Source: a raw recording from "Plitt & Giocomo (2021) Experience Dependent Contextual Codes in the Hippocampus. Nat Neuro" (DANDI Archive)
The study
Head-fixed mice ran virtual linear tracks whose appearance could be blended between two extremes (morph 0 and 1) during two-photon imaging of hippocampal CA1 through an implanted cannula. It asks how prior experience shapes how CA1 represents position and context. Rare morph mice trained largely on the extremes; frequent morph mice saw all morphs equally often.

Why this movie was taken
It is one of many sessions, and the excerpt was not chosen for what it shows. Awake female rare morph mouse R4 (CaMKII-cre), CA1 pyramidal cell layer, GCaMP6f in excitatory neurons (AAV1-CAG-FLEX), brighter when calcium rises. Left: fluorescence. Right: same field, rise above each pixel's clip median divided by local noise; bright spots are active cells, fine speckle is noise. 140 frames, 0-44.95 s, about 0.32 s apart. Laps: 45 (morph 0.5) 2.8-10.3 s; 46 (morph 0) 21.2-28.1 s; 47 (morph 0.5) from 38.9 s to past the end; reward 44.6 s (360 cm). The mouse also runs between laps (2 s mean speeds 29-81 cm/s throughout). Five raw frames averaged per frame, pixels binned 2x2, rigidly aligned, smoothed over neighbouring frames; brief events are blurred and cells active for most of the clip may be muted at right. Scale not recorded; view may be rotated or mirrored.

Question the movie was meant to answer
Which cells change in calcium signal, when, and does this relate to laps, track position, morph, running or reward?

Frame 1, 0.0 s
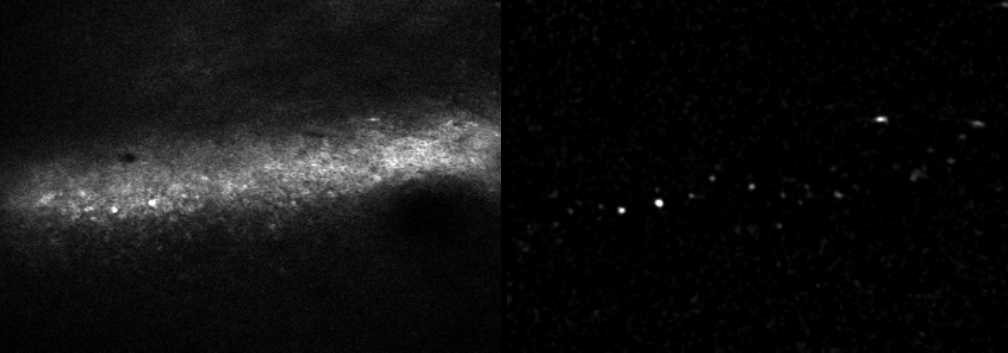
This is the pyramidal layer of CA1, where excitatory cell bodies lie packed in a thin sheet; the imaging plane cuts it as an oblique band, with the dim zones either side probably neuropil of neighbouring layers and the dark gap beneath one end probably a vessel's shadow or tissue out of plane. When a pyramidal neuron fires, especially in bursts, calcium enters through voltage-gated channels and GCaMP6f brightens within a fraction of a second, then fades more slowly, so the signal trails the spikes. In running rodents, many CA1 cells fire only in a place field, driven by CA3 and entorhinal input and kept sparse by inhibition, and changing the surroundings can remap them. The experiment asks whether intermediate morphs recruit patterns learned for the extremes.

Now the mouse is between laps, 2.8 s before lap 45, yet the network is already sparsely active. Two neighbouring, compact somata in the band are far above their own medians, and a few others are weakly raised, while most labelled cells sit near baseline. A flattened active spot on the layer's opposite edge could be a process or a cell cut obliquely, or residual motion of a bright edge. One frame cannot tie any of these to position, running or reward.

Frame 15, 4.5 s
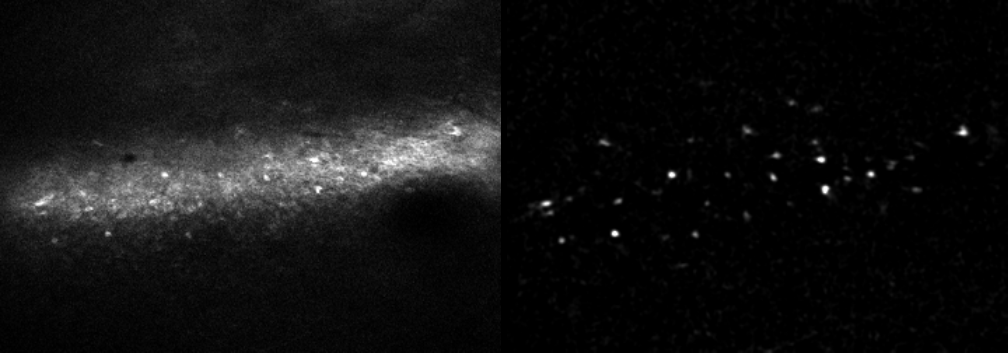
CA1 has exchanged one sparse active group for another as lap 45 (morph 0.5) begins. Before the lap, the two initially active cells were joined by others along the layer by 1.6-2.3 s. Most of this group had dimmed by 2.9 s, just after lap onset, and was near baseline by 3.9 s, when a largely different set of somata lit up. The new set is itself staggered: several cells stay bright to 4.5 s, one beside the dark gap has already faded, and others are only now rising.

Because the mouse was also running before the lap, running alone does not easily explain the switch. Track-start position, the appearance of the scene and speed changes remain candidates; place-field firing is probable, but needs repeat laps.

An elongated source outside the layer peaked near 1.6 s and faded over about a second, as a calcium transient would, perhaps in a dendrite or an out-of-focus cell. The flattened spot noted earlier also faded gradually, making residual motion less likely.

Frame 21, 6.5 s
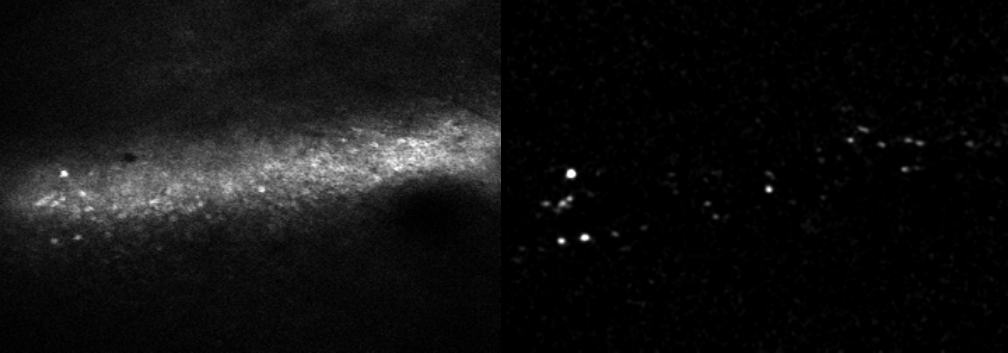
CA1 activity passes from cell to cell as the mouse moves through lap 45, rather than staying in one persistent ensemble. Most of the group that was bright at 4.5 s fades over the next one to two seconds, roughly as expected when firing stops and calcium is cleared, while other cells take over at staggered times. At one end of the layer, an elongated source dims from 5.2 s as a close pair beside it brightens by 5.5-5.8 s. A compact soma near the layer's edge then rises from faint at 5.8 s to the strongest signal at 6.5 s. A mid-layer cell peaks near 5.8 s and is already declining.

Such a sequence is what successive place fields would produce, but elapsed time or changing speed could give the same order on a single lap. Cells close together peak at different times, which argues against a regional brightness change. Fewer cells are strongly active at 6.5 s; whether fields are sparser here is unknown.

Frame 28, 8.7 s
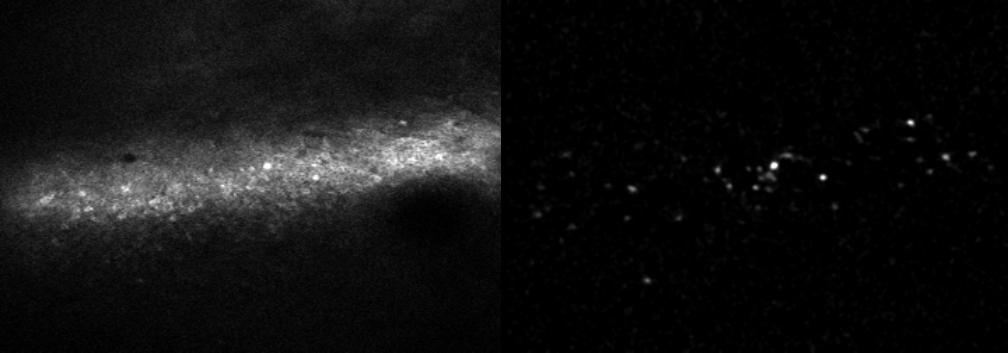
CA1 hands activity to yet another set of cells as lap 45 continues. The close pair that brightened at 5.5-5.8 s has faded by 7.4 s. The compact edge soma and a different pair, at the layer's lower edge, stay strong to about 7.1 s, drop sharply by 7.8-8.1 s and are near baseline by 8.4-8.7 s, as expected if their firing stopped and calcium was then cleared. The lower pair is slightly offset, one cell fading before its neighbour, so the two probably do not share a single drive.

Meanwhile a loose group of mid-layer cells has risen by 7.8 s, more weakly. Most of them dim as one soma among them becomes the strongest by 8.7 s. Near the dark gap, a flattened source is bright from 7.1 to 8.1 s, then gives way to another cell. This is the most abrupt exchange since the lap began, as the mouse passes about 350-390 cm, so a landmark or expected reward there is a candidate.

The local grouping may be chance, since CA1 place fields generally show little anatomical order. Reward delivery cannot explain this turnover, as none is listed here. Successive place fields remain likely, but a single lap cannot separate position from time or speed, or reveal any morph effect.

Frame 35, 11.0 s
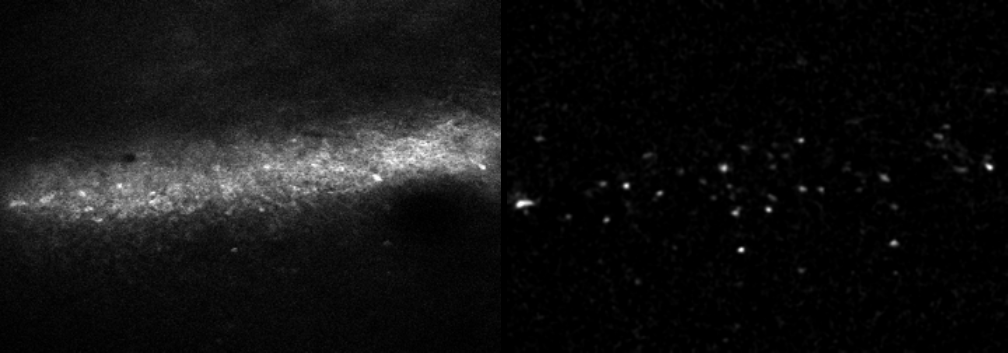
CA1 changes its active set again around the end of lap 45 (10.3 s). The mid-layer soma that dominated at 8.7 s stays strong to about 9.4 s and is close to baseline by 10.3 s, while its companion farther along the layer fades sooner. An elongated source beside the dominant soma outlasts it, still visible at 10.3 s, and two cells near the dark gap peak around 9.4-9.7 s.

By 10.3 s a different, scattered set is rising, and it strengthens to 11.0 s: a flattened source at the far end of the layer, a cell at the opposite end, several mid-layer somata and two compact sources outside the band, probably displaced excitatory cells or dendrites. One of these is already faint at 9.7 s, so the changeover is not a single switch at lap end.

Listed reward cannot explain it, and the mouse keeps running. Track-end position, the transition out of the lap or a speed change could; lap 46 offers a comparison, though its morph differs.

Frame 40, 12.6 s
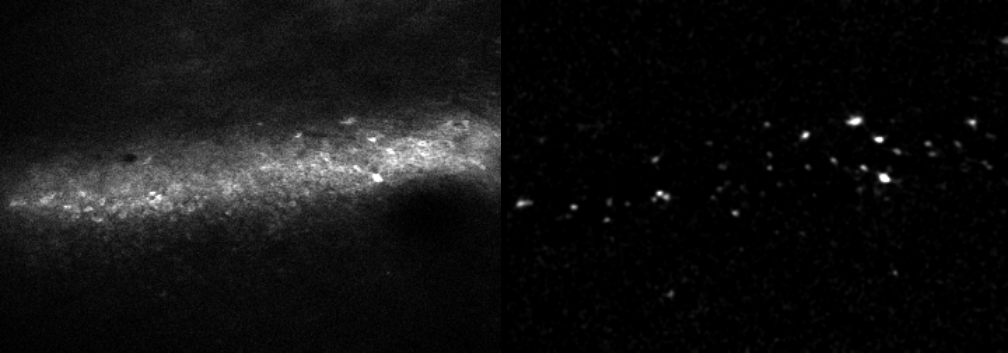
CA1 keeps handing activity from cell to cell after lap 45 has ended, so this turnover does not require a lap in progress. The two sources outside the band fade from 11.0 s and are nearly gone by 12.3-12.6 s, while the flattened source at the far end of the layer holds until about 12.0 s before dimming.

A new group builds near the dark gap. The soma at its edge, already moderately active at 11.0 s, climbs to become one of the strongest signals by 12.6 s, probably because continued firing adds calcium faster than it is cleared. A source on the layer's opposite edge rises from faint over the same period. Between them, one cell peaks near 12.0 s and declines as others rise, which argues against a shared shift in focus.

Ongoing running, time since lap end or cues between laps could drive this order. Sequential firing alone is therefore weaker evidence for track place fields than earlier notes implied.

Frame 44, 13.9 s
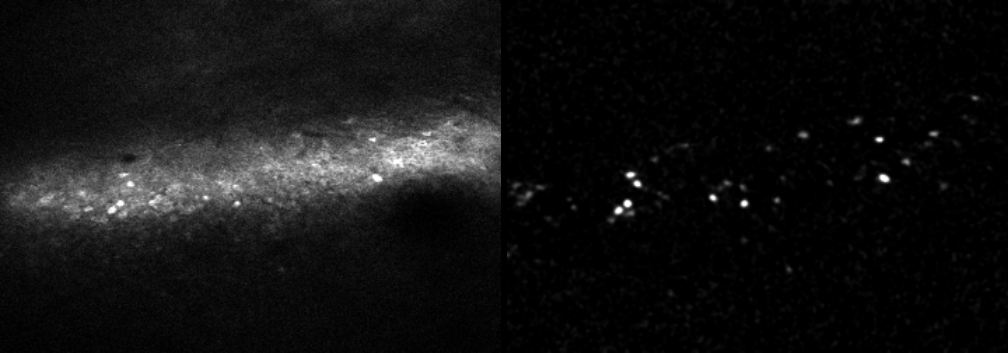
CA1 recruits a new group of cells 2.6-3.6 s after lap 45, away from the dark gap, while the earlier group there only partly switches off. One mid-layer soma and another farther along the layer climb from faint to strong between 12.6 and 13.3 s, and a neighbour of the first follows by 13.6 s. Three cells close to the farther soma then join, two clear at 13.6 s and the third strong only at 13.9 s. These fast rises probably reflect bursts; the staggered onsets argue against one common trigger.

A small cluster between these groups fades over about a second. The source on the layer's opposite edge dims, and the cell beside it peaks around 12.9-13.3 s before following. The soma at the dark gap stays strong throughout, probably through continued firing, so cells differ in how long they stay active.

Neither a listed lap nor reward coincides with this recruitment. Distance run, elapsed time, speed or between-lap cues remain possible; the close grouping could be shared input or chance.

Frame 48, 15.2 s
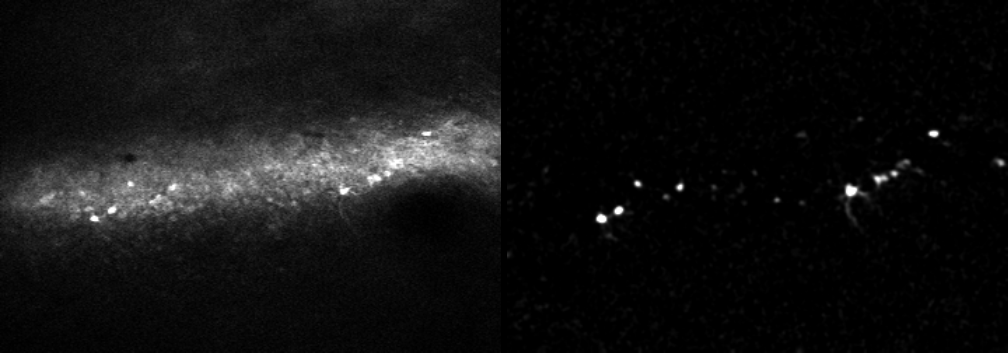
CA1 continues its turnover between laps, and one pyramidal neuron now shows calcium beyond its soma. Beside the dark gap, this cell is faint at 14.6 s, strong by 14.9 s and stronger still at 15.2 s, with a thin curved process running out of the layer and a shorter one to its side. These are probably dendrites, filled with calcium by back-propagating spikes or local dendritic spikes during a burst. Soma and process brighten together within the averaging, so the frames cannot show which led. Most other active cells show no such processes, perhaps because theirs leave the imaging plane.

The long-active soma at the gap weakens after 14.2 s as adjacent cells rise. Farther along, two of the recently recruited group fade by 14.6 s, two persist, and a new neighbour becomes strong by 14.9 s. The two mid-layer cells decay over about a second.

No listed lap or reward event falls here; distance, time, speed or between-lap cues remain candidates.

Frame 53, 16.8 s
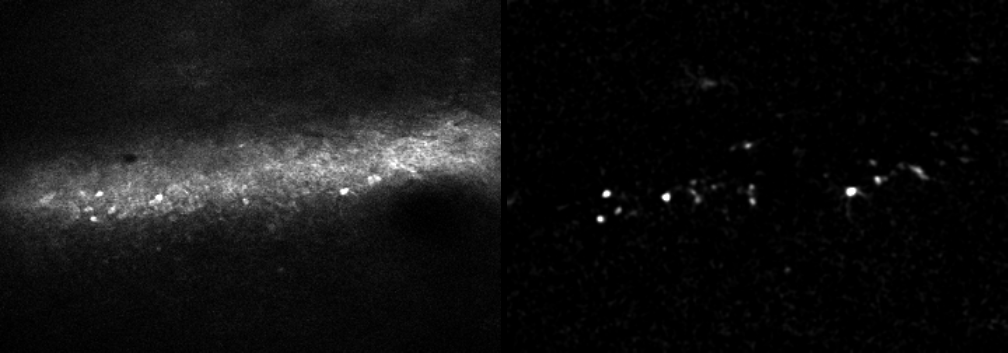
CA1 keeps replacing active cells between laps, and the neuron with the visible process beside the dark gap shows its compartments losing calcium at different rates. Its process fades by 15.8 s while its soma stays bright, probably because a thin dendrite, with more membrane per volume, clears calcium faster, or because later spikes invaded it less. The process is faintly visible again at 16.8 s as the soma strengthens, hinting at a second burst.

Elsewhere, one mid-layer soma climbs from faint at 15.2 s to strong by 15.8 s and holds, while its two previously active neighbours fade. The bright pair farther along dims from about 16.2 s, unequally, as a cell beside it rises to strong by 16.8 s. Several mid-layer sources rise weakly at staggered times. A faint branching signal well outside the layer at 16.8 s is probably dendritic.

No listed lap or reward falls here, so distance run, time, speed and between-lap cues remain unresolved.

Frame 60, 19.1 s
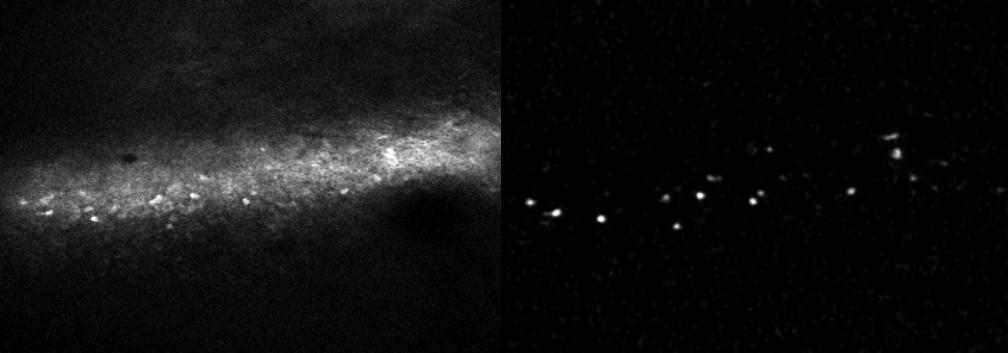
CA1 replaces most of its active set again before lap 46, and the neuron beside the dark gap supports the second burst suggested earlier. Its processes are clearest at 17.1 s, weaken by 17.5 s and are lost by 18.1 s, while its soma stays strong to about 18.1 s and declines through 19.1 s. This repeats the faster dendritic loss, as expected if calcium clears sooner from thin branches once firing slows. The branching signal outside the layer follows its own transient, strongest at 17.1-17.5 s and faint by 18.4 s.

Mid-layer, one soma rises by 17.5 s, a touching neighbour joins by 18.1 s, and both fade as other cells take over. Toward the far end, one previously active cell fades while its neighbour persists, and two new somata light up in turn at 18.4 and 18.8 s. Sources above the gap also strengthen.

The mouse is still between laps with no reward listed, so these onsets cannot be responses to lap 46; distance, time, speed and between-lap cues remain possible.

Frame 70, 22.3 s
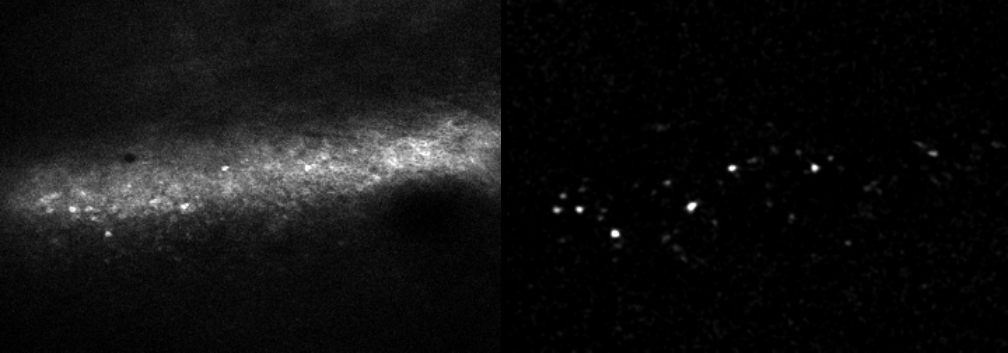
CA1 passes through a sparser phase as lap 46 (morph 0) begins at 21.2 s, then recruits a largely new set of cells. The old set had already started to shut down: most cells strong at 19.1 s weaken by 20.0-20.7 s, so lap onset cannot have triggered their decline. A cell near the dark gap and another mid-layer one still rise and fade in this period. One soma toward the far end, strong with only partial dips since 14.9 s, stays so to 21.3 s, probably through continued firing, then drops to near baseline by 22.3 s. The exchange is then almost complete: none of the cells strong at 20.7 s is still strong at 22.3 s.

As it fades, its neighbour climbs from faint at 21.3 s to very strong at 22.3 s, and a mid-layer cell rises similarly. Several others become bright only after 21.7 s.

Lap 45 also brought a new set about 1.1 s after onset, so this second case strengthens a link to track start or its scenery. At least one cell returns: the neighbour now rising was also strong at 4.5 s, at a similar track position (about 85 cm now, 105 cm then), as a place cell would be. Most of the other early cells differ from those of lap 45; the morph or lap-to-lap variability could explain that.

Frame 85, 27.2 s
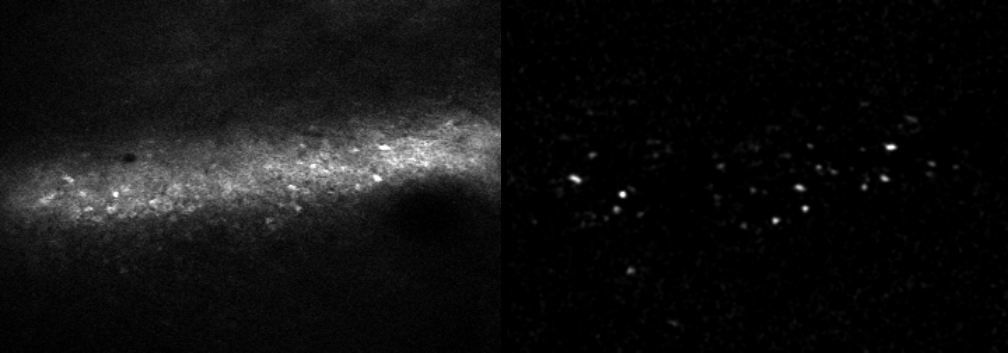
CA1 runs through two waves of activity as lap 46 (morph 0) proceeds, with a thin phase between them. The cells strong at 22.3 s shut off at different times: a compact soma at the layer's edge is weak by 23.3 s, while a mid-layer cell persists to about 23.3 s and is nearly gone by 24.6 s. Toward the far end, one soma is already bright at 23.3 s and a neighbour catches up by 23.9 s. Both hold to 24.6 s, then fall close to baseline by 25.5 s, when few cells anywhere are strong. A source above the dark gap follows a similar course.

A different set then builds. One soma rises from faint at 25.2 s to strong by 25.9 s and stays so, probably through repeated firing, while a cell on the layer's lower edge peaks near 26.5 s and a flattened source above the gap is bright by 27.2 s.

Place coding gains support here. The far-end soma bright at 23.3 s is the edge soma that dominated lap 45 at 6.5 s, and it fires over an overlapping stretch of track (about 165-265 cm now, 225-315 cm then) after silence between the laps. The abrupt exchange at 25.2-26.2 s (about 305-370 cm) also falls near the place where lap 45 changed most abruptly, so a shared landmark or expected reward is possible. No reward is listed. Time since lap start was similar in both laps, so it remains an alternative; a morph effect cannot be judged from one lap.

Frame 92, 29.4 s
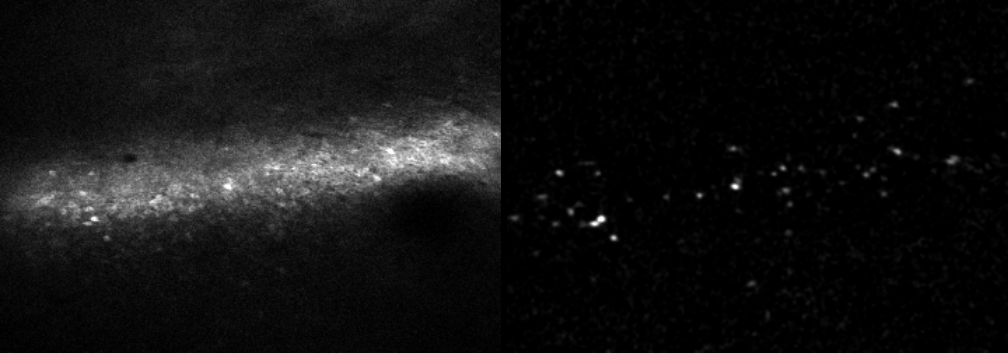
CA1 exchanges most of its strongly active cells as lap 46 ends (28.1 s). Toward the far end, a compact soma and an elongated source stay strong to 27.8 s, then fall sharply by 28.5 s, as does the flattened source above the dark gap. Their firing probably stopped near the track end, leaving calcium to clear. A source well outside the layer instead peaks at 27.8 s and fades through 28.8 s, so the cells do not all switch off together.

Replacements overlap this decline. Two touching sources at the layer's lower edge, faint before lap end, are strong by 29.1 s and remain so. The stronger of them is the far-end soma that was active for over six seconds before lap 46; it fell silent on the track and rises again within about 0.4 s of leaving it, so it seems tied to the between-lap condition. A mid-layer soma climbs from faint at 28.5 s to strong by 29.1 s, while one beside it and another toward the far end brighten only briefly.

Lap 45 also ended with turnover that began early, so track-end position or approach cues may end the lap cells' firing, while leaving the track may recruit others. Speed remains possible, no reward is listed, and one morph 0 lap cannot show a morph effect.

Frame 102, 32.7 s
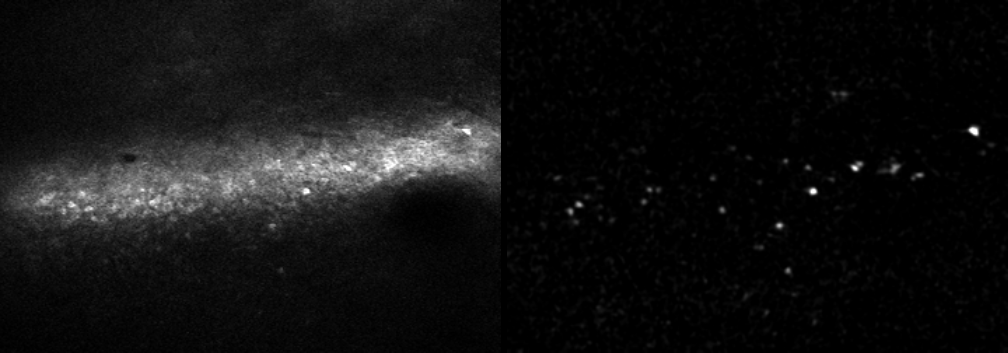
CA1 carries its between-lap turnover through several handoffs, 2.0-4.6 s after lap 46 ended, with some neurons active briefly and others held on. The lower-edge pair weakens by 30.1 s, and the mid-layer soma peaks at about 29.4 s, then is faint by 30.7 s.

Above the dark gap, one cell is brightest at 30.1 s and its neighbour at 30.4 s; both fade by 31.0 s. At that end of the layer, another soma is strong at 31.0-31.7 s and almost gone by 32.7 s, while the cell beside it goes from faint to very strong. This offset suggests separately timed drive rather than one common input.

By contrast, a soma at the layer's lower edge rises by 30.4 s and stays strong to 32.7 s, as does a compact source outside the band from 30.7 s, probably through repeated firing.

No lap or reward is listed here. This second between-lap sequence again shows that turnover needs no listed lap. It is not a repeat of the first: at matching delays after lap 45 mostly other cells were active, which argues against a fixed code for time since lap end. Distance, speed and cues remain unseparated.

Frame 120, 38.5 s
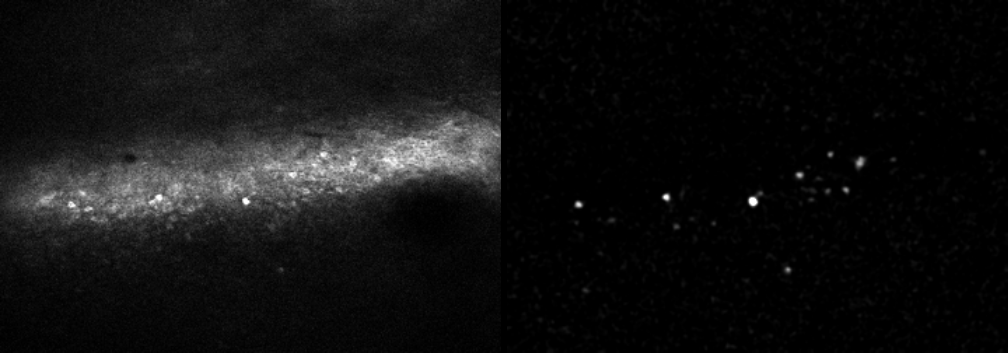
CA1 keeps handing activity between cells until just before lap 47 (38.9 s), but a few neurons stay active or return. Above the dark gap, the very strong soma of 32.7 s is weak by 33.6 s, and two closely spaced sources are strong at 34.6 s, then fade over one to two seconds. Mid-layer, one soma climbs from 35.6 s to a peak near 36.5 s; two below it are strong at 37.5 s and much weaker by 38.5 s, while another climbs from moderate at 37.5 s to strong by 37.8 s and is the strongest signal at 38.5 s. That last rise precedes lap 47, so lap onset cannot have triggered it.

By contrast, a far-end soma stays active from 33.6 to 38.5 s, probably through repeated firing. A mid-layer cell strong at 33.6 s falls close to baseline by 36.2 s, then recovers well by 38.2 s, and a compact source outside the band also returns after disappearing. These returns do not fit a strict single-pass sequence; renewed input or recurring cues are possible.

Some cells also recur from the interval before lap 46. The strongest soma of 38.5 s was bright at 18-20 s, and another soma strong now was bright at 15.5-19.4 s, yet both were silent on lap 46. Their firing appears tied to being off the track, though not to a fixed delay after leaving it.

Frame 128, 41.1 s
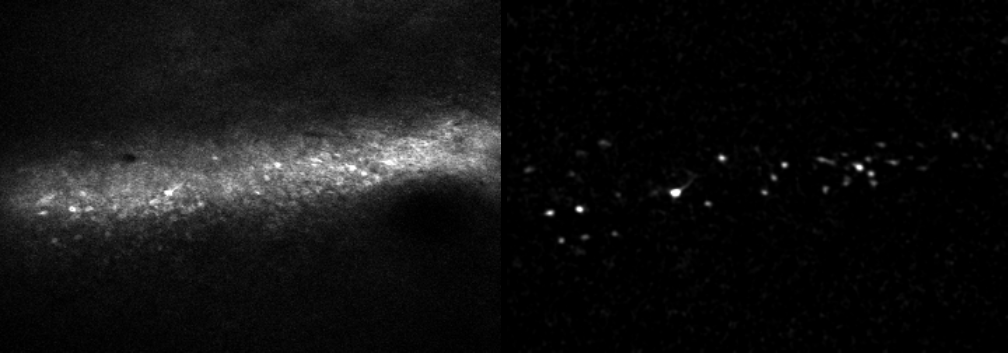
CA1 swaps most of its active set as lap 47 (morph 0.5) begins at 38.9 s. The mid-layer soma that was strongest at 38.8 s has fallen sharply by 39.5 s, and the compact source outside the band has faded, while another mid-layer soma is now strong. Recruitment continues in steps: a source below the layer peaks near 40.1 s and is almost gone by 40.7 s, when a broader set is active along the layer.

One new neuron goes from undetected at 40.1 s to very strong by 40.7 s, with a process running obliquely across the layer. This is probably a dendrite filled by a burst, as in the neuron beside the dark gap. An elongated signal above the gap may also be dendritic.

This third turnover near lap start strengthens the link to track start or its cues, and here some of the same cells come back. One mid-layer soma fires at about 80 cm, having fired near 60 cm in lap 45; another, above the gap end of the layer's middle, fires near 60 cm as it did in lap 46. Both were silent between laps, as place cells tied to the early track would be. A source above the gap brightens before onset and stays strong to about 40.1 s, so the exchange is slower than at the other two lap starts. Similar time since lap start, and speed, remain alternatives.

